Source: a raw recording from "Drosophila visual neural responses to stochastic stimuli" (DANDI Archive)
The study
The authors image neurons of the motion-detection circuit in the optic lobe of living fruit flies viewing visual stimuli, and alter ion channel expression in single cell types to ask how the timing of inputs sets the speed tuning of motion detection. Mi1 neurons give excitatory input to T4, the direction-selective cells for light edges.

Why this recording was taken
It is a control (Mi1_GC6f, female, no manipulation listed), one of many recordings; others include flies expressing the sodium channel NaChBac in Mi1. One two-photon fluorescence panel (930 nm excitation) shows Mi1 neurons with GCaMP6f, brighter when calcium rises. The clip lasts 59.69 s (195 frames, about 0.31 s apart, each averaging 4 raw frames), so faster changes are blurred. Times assume 13 Hz; the series header says 3 Hz, taken to be an error. The stimulus during the clip and its timing are not stored; stripes or uniform flicker are probably stray stimulus light. Frames appear already motion-corrected, which can leave black margins and jumps. 1 px smoothing, fixed contrast, gamma 0.9, enlarged 2x; no added bleaching correction. Scale and orientation unknown. The clip was not chosen for its content and may be uneventful.

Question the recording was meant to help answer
How does calcium in unmanipulated Mi1 neurons change over time during visual stimulation?

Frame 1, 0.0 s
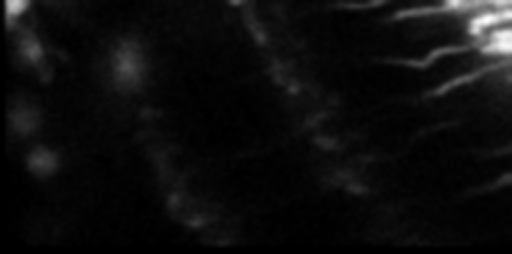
Mi1 neurons carry the light-increment (ON) signal through the fly's medulla, about one cell per visual column. In earlier work, each Mi1 has a soma in the medulla cortex and a neurite that crosses the layers, with arbors mainly in M1, M5 and M9/10. L1 is a major input: light reduces its inhibitory glutamate release, so Mi1 depolarises, calcium enters through voltage-gated channels, and its terminals release acetylcholine onto T4 dendrites in M10. T4 compares Mi1 with inputs of different timing from neighbouring points, so how fast Mi1 rises and decays helps set the preferred speed. This control asks what that time course looks like with native channels, the baseline for NaChBac flies.

GCaMP6f is dim but detectable in two roughly parallel, beaded bands, probably Mi1 arbors in two medulla layers, repeated column by column; which layers cannot be assigned without orientation. The kinked fibres beside them are probably the columnar neurites of the same cells, and the very bright mass they lead to looks like several thick neurite segments lying close together. Rounded, diffuse spots on the far side may be somata; if they are Mi1 somata, the nearer band would be the distal one. The weak band signal fits low calcium, but low expression or depth would look the same, so one frame cannot establish a resting state.

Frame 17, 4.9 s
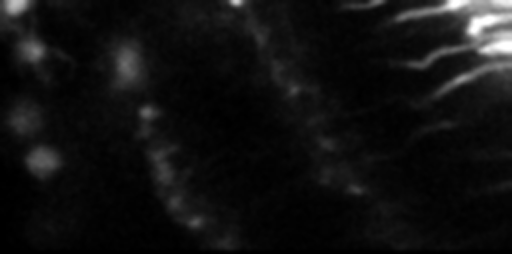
Mi1 arbors in the band nearest the rounded spots probably take up calcium together late in this interval. Their beads stay low, or fade slightly, until 3.7 s, are about twice as bright by 4.0 s and roughly three times as bright at 4.9 s. The other band about doubles from its 3.4 s low, a gain roughly half as large. A near-synchronous rise along many beads, probably spanning several columns, fits a shared drive such as a broad light increment releasing Mi1 from L1's glutamatergic inhibition, but without stimulus timing this remains a guess. If both bands belong to the same cells, the difference could reflect unequal calcium entry, with channels or inputs concentrated in one layer, or different sensitivity in the two arbors.

The rounded spots and the fibres brighten too, the spots clearly after the nearby beads, as expected if calcium or indicator in larger compartments responds more slowly. Tissue movement is an alternative, but sideways displacement is negligible and the bright mass changes far less than the beads, so a uniform brightness change cannot explain the gain. Small focal shifts could still add to it; a later decay in place would strengthen the calcium reading.

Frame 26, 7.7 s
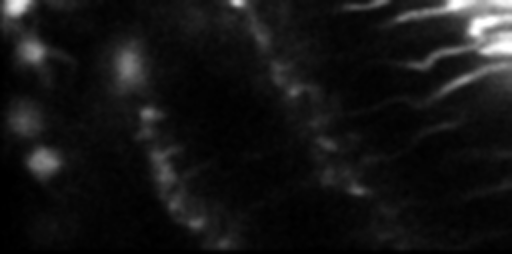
Mi1 arbors in both bands probably go on gaining calcium, reaching a peak at 7.7 s. The beads nearest the rounded spots dip by less than a fifth at 5.5 s, climb past their 4.9 s level by 5.8 s, and end about a third brighter than at 4.9 s. The fibre-side band climbs more slowly, mostly after 6.5 s, and ends about 40% brighter, so the earlier difference between bands is not a fixed inability of one arbor to respond. Continued shared depolarisation, with voltage-gated entry exceeding extrusion, could drive this, but no stimulus timing confirms it.

The sharpest drop, a single frame at 6.5 s, is probably not calcium. The rounded spots fall by about a third in the same frame, the tissue jerks sideways, and a process at the field edge appears abruptly, all of which point to a brief focal shift.

At 7.7 s, thin processes run from the fibres toward the nearer band, and a faint one leaves the other band into the gap, supporting the reading of Mi1 neurites linking layers. Whether the fibre side is distal is still open: the rounded spots could equally be Mi1 somata, which would put the distal layer on their side.

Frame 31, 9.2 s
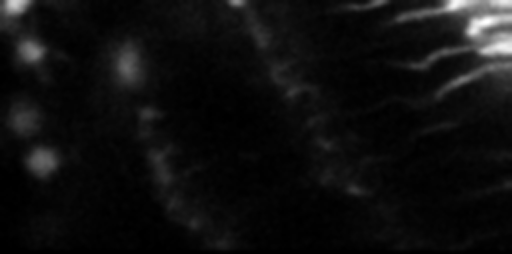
Mi1 arbors in both bands probably lose calcium over this interval, on the same schedule but to different depths. Beads in each band fall by about a quarter by 8.0-8.3 s, regain part of it by 8.6-8.9 s, then drop together at 9.2 s. That last step removes nearly half of the signal in the band nearest the rounded spots, but only about a fifth to a quarter in the fibre-side band. If both belong to the same cells, calcium entry or clearance may differ between layers. Falling excitatory drive would close voltage-gated channels and let pumps and buffers clear calcium; a loss within about one 0.3 s frame is plausible for GCaMP6f.

The final drop cannot be assigned to calcium alone. Rounded spots brighten sharply at 8.9 s and dim with the beads at 9.2 s, and thin processes fade too, so a focus change probably contributes. The thick fibres keep their outlines and change less, though the brightest may hide change through saturation. The spots could instead be Mi1 compartments sharing the calcium signal, so they are not a safe calcium-free reference.

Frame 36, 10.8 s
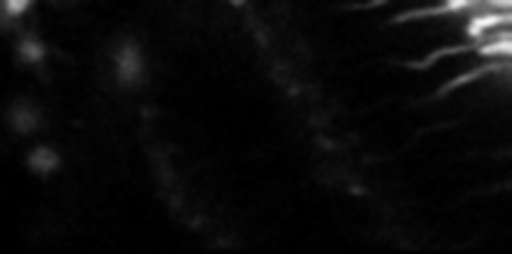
Mi1 arbors in the band nearest the rounded spots probably keep losing calcium, now as a tail after the abrupt drop at 9.2 s. Their beads halve again by 10.8 s, with no rebound. The fibre-side band also keeps fading, by about 40%, and since it fell less at 9.2 s its decay is the slower of the two. With little new entry through voltage-gated channels, pumps and buffers would lower calcium gradually, and GCaMP6f's own unbinding would lengthen the tail.

The rounded spots lose about 40% over the same time yet hardly change shape or position, while the thick fibres keep their outlines and lose only 10-20%. That is the decay in place that would favour calcium, and it suggests the spots contain indicator following a similar drive, as Mi1 somata or other labelled compartments might. If they are Mi1 somata, the nearby band would be distal rather than the fibre-side one. A slow, regional focus drift remains possible, since some thin processes also weaken; saturation may hide change in the brightest fibres.

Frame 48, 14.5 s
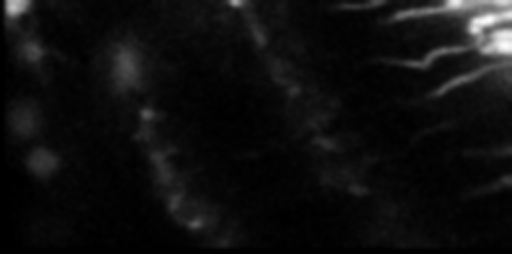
Mi1 arbors in the band nearest the rounded spots probably take up calcium again after about three seconds near their low level. Their beads stay dim through 12.9 s, begin a slight recovery at 13.2-13.8 s, most visibly in those farthest from the large diffuse spot, and roughly double along the whole band at 14.2 s. The fibre-side band also doubles from its 12.9 s low by 14.5 s, to a lower level and most strongly in the stretch farthest from the rounded spots' lower end. Renewed depolarisation opening voltage-gated channels could explain the rise, whether from visual drive or spontaneous activity.

Tissue shifts at 14.5 s, when fibre tips and the bright mass change outline and a process at the field edge brightens. However, the beads had already made most of their gain one frame earlier, so that shift alone poorly explains it.

The rounded spots climb from their own 12.9 s low but most have only partly recovered when the beads are bright. They therefore rise later than the band, which fits a slower compartment under a similar drive, though focus may also hold them back.

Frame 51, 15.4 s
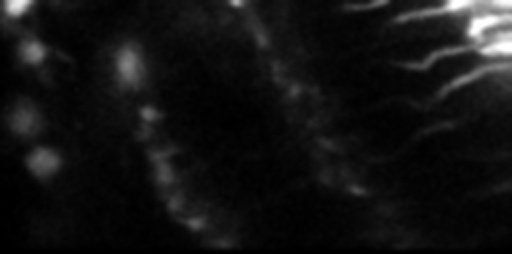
Mi1 arbors in both bands probably gain more calcium, completing the rise that was under way at 14.5 s. The band nearest the rounded spots pauses at 14.8 s and then climbs, ending about a third brighter at 15.4 s. The fibre-side band dips at 14.8 s and also ends about a third above its starting level. Sustained depolarisation, with entry through voltage-gated channels still exceeding extrusion, could produce this second stage.

Most of the rounded spots, including the large diffuse one, brighten steadily and gain more in proportion, about 70-80%, after the nearby beads had made most of their rise. If they are Mi1 compartments such as somata, slower calcium build-up in a larger volume could explain the lag. Focus contributes as well: tissue settles back from the 14.5 s shift, one fibre reveals a thin, curved continuation toward the nearer band, and fibres farther along fade between 14.5 and 14.8 s. The continuation is further anatomical support for neurites running toward that band, rather than evidence of growth or activity.

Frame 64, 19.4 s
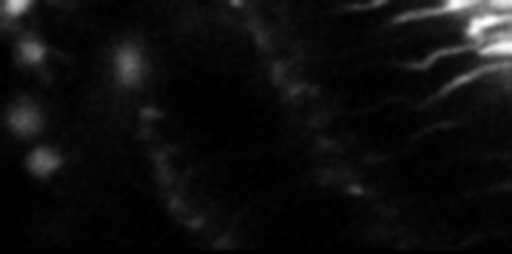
Mi1 arbors probably hold raised calcium until about 18.8 s, then lose it quickly. Beads in the band nearest the rounded spots waver slightly, dipping near 17.2 s and recovering by 18.2 s, then fall sharply by 19.4 s without moving. The fibre-side band dims less and largely keeps its brightest bead. Loss of excitatory drive, closing voltage-gated channels while pumps and buffers clear calcium, could explain this.

The thick fibres keep their outlines and most of their brightness, favouring calcium over a large focus shift. The rounded spots and a thinner fibre also dim, though less than the beads, so some focus or overall brightness change remains possible.

This fall comes about 10 s after the one at 9.2 s, and the rises near 4 s and 13-14 s were similarly spaced. A slow repeating stimulus, such as alternating bright and dark periods, might drive Mi1 this way, but two cycles without stimulus timing cannot establish it.

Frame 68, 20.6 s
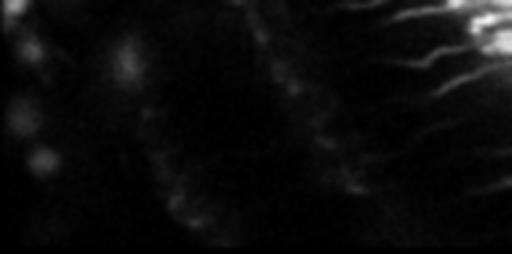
Mi1 arbors in the band nearest the rounded spots probably stay at low calcium after the fall at 19.4 s, with a further partial loss. Beads next to the large diffuse spot fade stepwise and halve by 20.6 s, while those farthest from it hold. The fibre-side band declines by about a fifth, its brightest bead included, although some beads look sharper. The rounded spots lose about a third, a later fall than that of the beads. Continued clearance by pumps, plus GCaMP6f's slow unbinding, could produce such tails, as suggested after 9.2 s, but calcium should not be read from this interval alone.

Tissue movement is clearer here. From 20.0 s the bright mass changes outline, the thin continuation of one fibre fades, and another process at the edge of the field strengthens. The thick fibres also dim, so the stable-fibre argument used for the earlier decay does not hold now. Opposite changes in neighbouring processes favour some focal shift on top of the calcium fall, and the uneven bead loss, with only the far end holding, may partly reflect arbors entering and leaving the plane.

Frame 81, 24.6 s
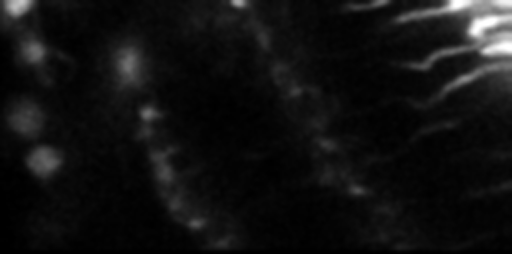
Mi1 arbors in the band nearest the rounded spots probably take up calcium again after about five seconds at a low level. Their beads show no sustained rise through 23.7 s, begin brightening at 24.0 s at both ends of the band, and are nearly three times as bright by 24.6 s. Renewed depolarisation opening voltage-gated channels would fit. The previous recovery began mainly at one end, so there is no sign of a fixed spread of activity along the columns.

The thick fibres hold or dim slightly at 24.0 s as the beads start to rise, which favours calcium. The bright mass and the fibre's thin continuation had also shifted by 21.8 s, while the beads stayed dim. By 24.6 s fibres and rounded spots brighten too, the spots nearly doubling within the last two frames. The fibre-side band rises by about two-thirds, starting a frame later than the beads, so it takes part in the response as well, with a smaller gain. Some of this last step may be focus.

This third rise comes roughly 10 s after the second, modestly strengthening the case for a slow repeating drive, though spontaneous activity remains possible.

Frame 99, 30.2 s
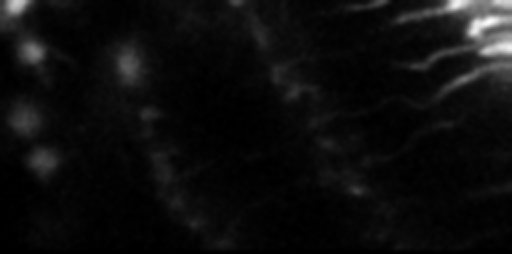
Mi1 arbors in both bands probably hold and build up raised calcium for about five seconds, then lose it abruptly. Beads nearest the rounded spots climb to 27.4 s, dip at 28.0-28.3 s, peak again at 28.6-28.9 s and fall together between 29.2 and 30.2 s, losing about two-thirds of their signal. The fibre-side band climbs more gradually, by about two-thirds, to its strongest signal so far at 28.6-28.9 s, and then halves. Withdrawal of depolarising drive, with pumps and buffers outpacing entry, would fit.

The dip around 28 s, which beads and spots share while the bright mass and fibres shift and a process at the field edge brightens, is probably focal. That process is fading during the 30 s fall, so the fall is less easily put down to movement.

Falls near 9, 19 and 29 s now follow rises near 4, 14 and 24 s, strengthening the case for a stimulus of roughly five seconds on, five off. In earlier work Mi1 answers a 5 s light step with a transient that relaxes to a plateau within about 2 s [PMC6845231]. This phase keeps building instead, so repeated flicker or moving edges may suit it better than a plain step, though this is a guess.

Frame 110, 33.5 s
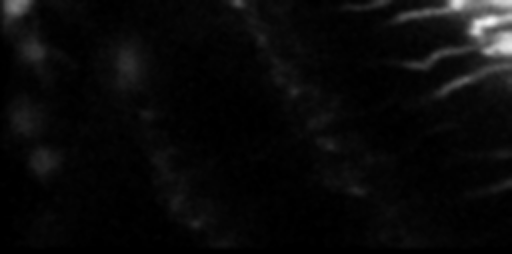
Mi1 arbors in the band nearest the rounded spots probably remain at low calcium after the fall at 30.2 s, with a slow further decline. Their beads dim by 30.8 s, hold roughly steady to 32.0 s, then weaken again from 32.3 s without a rebound. The fibre-side band fades by about a third, almost as much in proportion, although several of its beads look sharper at 33.5 s. Little voltage-gated entry, continued extrusion and GCaMP6f's slow unbinding could all contribute to this tail.

Part of the later loss is probably focal. The thin neurites toward the fibre-side band fade out by 32.9-33.5 s while the thick fibres persist, and at 33.5 s the bright mass changes outline, the rounded spots have lost about half their 30.2 s signal, and processes at the field edge strengthen. Such shifts also came near 6.5, 14.5, 21 and 28 s, in both high and low phases and about 7 s apart, so movement does not simply track the apparent ten-second cycle. It still makes the depth of a trough an unreliable measure of Mi1 calcium. The absence of a rise so far fits the suggested five-second low phase.

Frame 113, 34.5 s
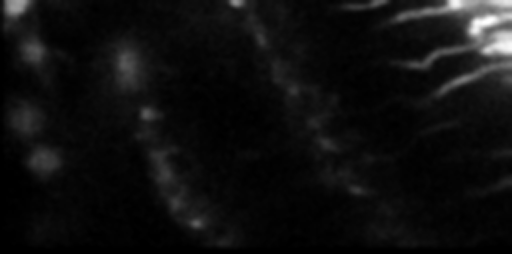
Mi1 arbors in both bands probably take up calcium again, ending about four seconds of low signal. Beads farthest from the large diffuse spot gain at 33.8 s, but a process at the field edge brightens in that frame while the rounded spots stay dark, so this early gain is probably focal. Beads along the whole band nearest the spots then brighten together at 34.2 s and reach about three times their 33.5 s level at 34.5 s. A shared depolarising drive opening voltage-gated channels across several columns would fit; at this frame rate its onset cannot be ordered along the band.

The fibre-side band rises by about two-thirds, so both layers respond, one more strongly. The thick fibres keep their outlines and gain about a third, while the rounded spots lag, gaining mainly at 34.5 s. Some refocusing may add to the gain, since the edge process is still bright.

This fourth rise arrives when a ten-second cycle predicted, making unrelated spontaneous activity less likely. A visual stimulus is the simplest guess; the tissue shifts recur at a shorter interval and do not share that rhythm.

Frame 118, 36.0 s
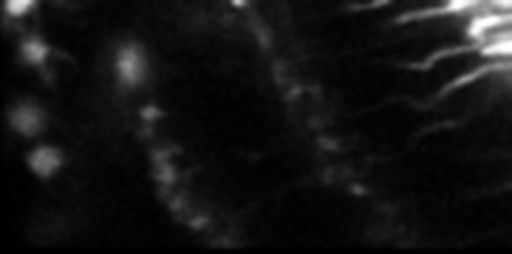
Mi1 arbors in both bands probably keep gaining calcium after the rise at 34.2 s. Beads nearest the rounded spots dip slightly at 34.8 s, recover by 35.1 s and end about 40% brighter at 36.0 s. The fibre-side band follows the same course and also ends about 40% above its 34.5 s level. Continued depolarisation, with entry still exceeding extrusion, would fit the early part of the suggested five-second high phase.

The rounded spots gain more, by about 80%, climbing from 34.8 s to 36.0 s after the beads had largely risen. The same order appeared at 15.4 s, so slower calcium build-up in larger compartments is a good candidate. Refocusing could add to it: thin neurites beside the thick fibres, and a faint one between the bands, become clearer while a process at the field edge weakens overall.

One spot shows a fine process extending toward the nearer band, suggesting it is a labelled cell body or swelling with a neurite. If it is an Mi1 soma, that band would be the distal one, though the cell need not be Mi1.

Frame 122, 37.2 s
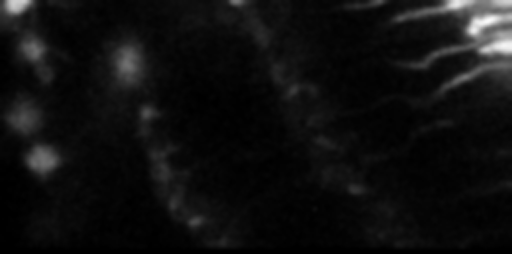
Mi1 arbors in both bands lose signal in the middle of what should be a high phase, but this is probably only partly a fall in calcium. Beads near the rounded spots dim at 36.3-36.6 s, pause or regain slightly at 36.9 s and end weaker along most of the band. The fibre-side band follows a similar course, though its brightest bead persists. A transient Mi1 response relaxing under sustained drive, as voltage-gated entry falls behind extrusion, could contribute.

Focus changes over the same steps: the thin continuation beside the thick fibres fades, partly returns at 36.9 s and weakens again, and the faint neurite between the bands disappears. The fine process from one spot also fades while a small swelling beneath it becomes clearer. The lowest rounded spot hardly dims, which argues against a uniform brightness loss. This decline starts earlier in the cycle than the previous falls, so it weakly counts against a steady five-second plateau.

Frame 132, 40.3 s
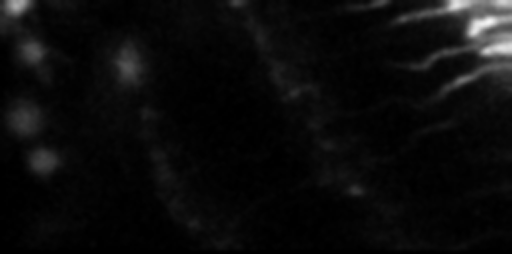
Mi1 arbors in the band nearest the rounded spots probably regain calcium briefly, then lose it at about the time a ten-second cycle predicts. Their beads brighten by 37.8-38.2 s, dip at 38.5-38.8 s, rebound fully at 39.1 s and then fall along the whole band, losing about two-thirds of their signal by 40.3 s. The rebounds show that the losses at 37.2 and 38.8 s were dips within the high phase, so they no longer count much against a roughly five-second plateau. Loss of depolarising drive, closing voltage-gated channels while pumps and buffers clear calcium, would fit this fourth fall, after those near 9, 19 and 29 s.

The fibre-side band follows the same dips but then loses only about half, and keeps its brightest bead, as in earlier falls. The rounded spots fade in place and later, staying fairly bright at 39.4-39.7 s when the beads have already dropped. The thick fibres hold their outlines but dim by more than a third from 39.1 s, and thin neurites weaken, so they carry some of the same signal or a focus change deepens the drop.

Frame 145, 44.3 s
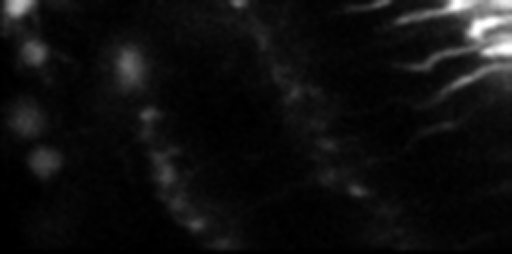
Mi1 arbors in the band nearest the rounded spots probably stay at low calcium for about four seconds, then take it up again abruptly. Their beads waver without a sustained rise through 43.7 s, double at 44.0 s and brighten further along the whole visible band by 44.3 s. The fibre-side band gains about half as much. A shared depolarising drive opening voltage-gated channels across several columns would fit.

Focus explains this rise less well than some earlier ones. A brief shift at about 42.2 s, when a process at the field edge brightens, leaves the beads dim. Thin neurites beside the thick fibres fade by 41.5-42.5 s and partly return by 43.1-43.7 s, and that refocusing does not restore the bead signal either. No such shift accompanies the rise itself. The thick fibres and rounded spots brighten by about half while the beads grow about two and a half times, which points to calcium.

This fifth rise, after those near 4, 14, 24 and 34 s, again meets the ten-second prediction. That regularity favours a repeating stimulus over spontaneous activity, although its timing remains unconfirmed.

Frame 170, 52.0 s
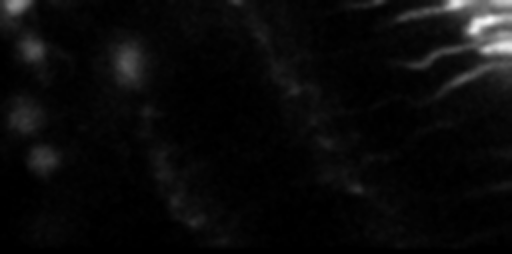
Mi1 arbors in the band nearest the rounded spots probably keep calcium high for about five seconds, then lose it rapidly. Their beads are strongest near 46.8 s, dip at 47.7 and 48.6 s, recover by 48.9-49.2 s, and then fall along the whole band from 49.5 s. Falling depolarising drive would close voltage-gated channels and let pumps and buffers clear calcium.

At 49.5 s the rounded spots, the thin neurites and most of the fibre-side band are still near their earlier brightness, which makes a uniform loss of light or focus a poor explanation for the bead fall. The other structures then follow: the fibre-side band and the spots drop from 49.8 s and keep declining to 52.0 s. The spots therefore lag the band rather than being independent of it, as expected of somata or other large compartments that clear calcium slowly. If both bands belong to Mi1, their layers differ in calcium entry or clearance; which of them is the M9/10 output arbor remains open.

A focus shift near 50.5 s, when a process at the field edge brightens, may deepen the later loss. This fifth fall again fits the ten-second cycle.

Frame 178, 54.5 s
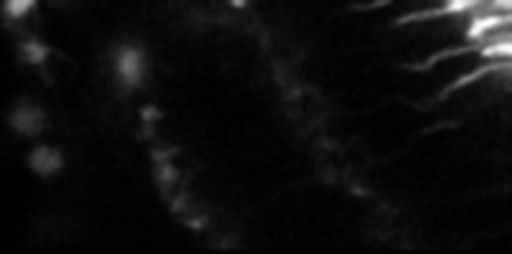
Mi1 arbors in the band nearest the rounded spots probably take up calcium again, ending about four seconds of low signal. Their beads stay dim through 53.5 s, brighten along the visible band by 54.2 s and reach about two and a half times their low level at 54.5 s. A shared depolarising drive, opening voltage-gated channels in several columns at once, would fit, with indicator kinetics and continued entry both possibly contributing to the second step.

The fibre-side band is slower here: it has gained only about half over its 53.5 s low by 54.5 s, so the early rise is concentrated in one layer. The thick fibres keep their outlines and hardly brighten over the rise. The rounded spots gain about half, less than the beads so far, as in earlier rises. One fibre's thin continuation and a separate neurite become clearer, which could be calcium in Mi1 neurites or slight refocusing, although no clear tissue shift accompanies this step. The beads' much larger gain favours calcium.

This sixth rise, after that near 44 s, again meets the ten-second prediction and strengthens the case for a repeating stimulus.

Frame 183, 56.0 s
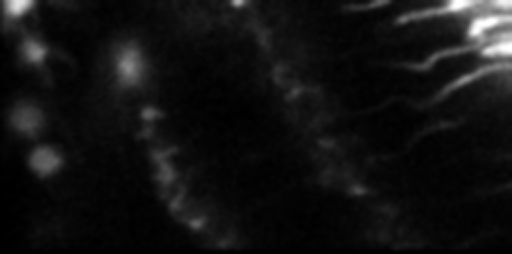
Mi1 arbors in both bands probably gain more calcium after the rise at 54.2-54.5 s. Beads nearest the rounded spots waver around 54.8-55.1 s and then end about a quarter brighter at 56.0 s, consistent with continued depolarisation keeping voltage-gated entry above extrusion. This fits the first part of the suggested five-second high phase.

The fibre-side band gains about 40%, mostly from 55.4 s, so it catches up about a second after the nearer band. Calcium rising more slowly in that layer is a reasonable explanation; refocusing could add to it, since the thin continuations beside the thick fibres fade at 55.1 s and become clearer by 55.7-56.0 s, and the faint neurite between the bands weakens.

The rounded spots gain about 40% as well, again after the beads had risen, as at 15.4 and 36.0 s. The tissue shifts recur at other intervals, roughly every 7-8 s, so slow calcium build-up in larger compartments now explains the repeated lag better than movement tied to the cycle.

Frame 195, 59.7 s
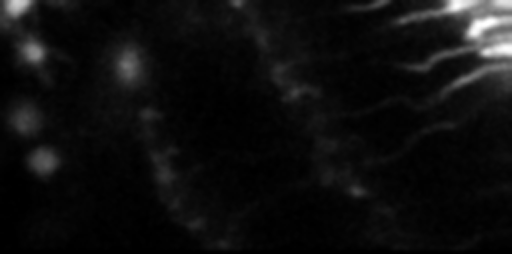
Mi1 arbors in the band nearest the rounded spots probably hold high calcium until about 58.5 s, then lose it along the whole visible band. Their beads stay bright to 58.5 s, weaken at 59.1 s and have lost about half their signal by 59.7 s, with the fall apparently still under way. Loss of depolarising drive, closing voltage-gated channels while pumps and buffers clear calcium, would fit.

The fibre-side band loses about a quarter over the same time, and the rounded spots a little less than a fifth, the same slower decay as in earlier falls. One neurite becomes traceable almost to the fibre-side band, and faint processes persist in the gap between bands, so a uniform brightness loss cannot explain the fall. These processes also support, without proving, that both bands belong to the same columnar cells.

This sixth fall, after those near 9, 19, 29, 39 and 49 s, completes a rhythm of roughly five seconds high and five low. A repeating visual stimulus remains the simplest guess, but without its timing, response latency and the decay set by native channels cannot be measured here.

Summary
Mi1 neurons relay light increments through the fly's medulla. In earlier work, light reduces L1's glutamatergic inhibition, Mi1 depolarises, voltage-gated channels admit calcium, and acetylcholine release excites T4. Here GCaMP6f probably reports calcium in two beaded bands of Mi1 arbors. Neurites traced between them, clearer in other control flies, support two layers of the same columnar cells.

Beads in the band nearest the rounded spots rose near 4, 14, 24, 34, 44 and 54 s and fell near 9, 19, 29, 39, 49 and 59 s, a period of 10.0 s. Their signal nearly tripled in each high phase. The fibre-side band and the rounded spots followed the same cycle, about doubling, but more slowly. Shared depolarisation followed by calcium extrusion could explain this. Tissue movement caused brief dips, clearest near 6.5 and 28 s, but the clearest shifts came about 7 s apart and so do not explain the ten-second cycle.

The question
The movie answers the question partly. Calcium in unmanipulated Mi1 arbors probably rises to about nine-tenths of its high level within roughly a second, stays high for about five seconds, level or slowly building, then falls mostly within a second. Less than a tenth of the bead signal remains 1 s after mid-fall, against over a quarter in the other band and the spots. The 28.9 s frame shows a high phase, 40.3 s a low one. The best evidence is the rise at 44.3 s and the fall from 49.5 s.

Stimulus timing is missing, so stimulus dependence, ON preference and latency remain unknown. Another clip from this fly and two of three other control flies also show a period near 10 s, which favours a shared stimulus schedule. Averaging and GCaMP6f kinetics blur faster changes, movement distorts amplitudes, and all durations depend on the assumed 13 Hz rate.

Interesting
1. One layer's arbors changed more, and faster, than the other's: its signal gain was nearly twice as large, and the other band lagged by about 0.4 s on rising and 0.6 s on falling. Local calcium channels, inputs or clearance could differ, or baseline fluorescence and focus. I am fairly sure of the difference, less of its cause or of which layer is which. Sparse labelling with a calcium-independent red marker, imaging both arbors of single Mi1 cells, would test it.

2. The signal stayed raised without a consistent early peak. In earlier work a 5 s light step gave Mi1 a transient that relaxed to a plateau within 2 s [PMC6845231]. Repeated or random flicker, which the dataset's title would allow, could sustain it. I am very sure of the rhythm, but not of its origin. Comparing logged steps, flicker and darkness would test it.

3. The rounded spots lagged the beads in every cycle, by about 0.5 s on rising and 1 s on falling. They may be Mi1 somata, where calcium builds and clears slowly, which would make the nearer band the distal one; other labelled cells are possible. I am fairly sure of the lag and unsure of the identity. Tracing their neurites in a volume with cell-type markers would settle both.

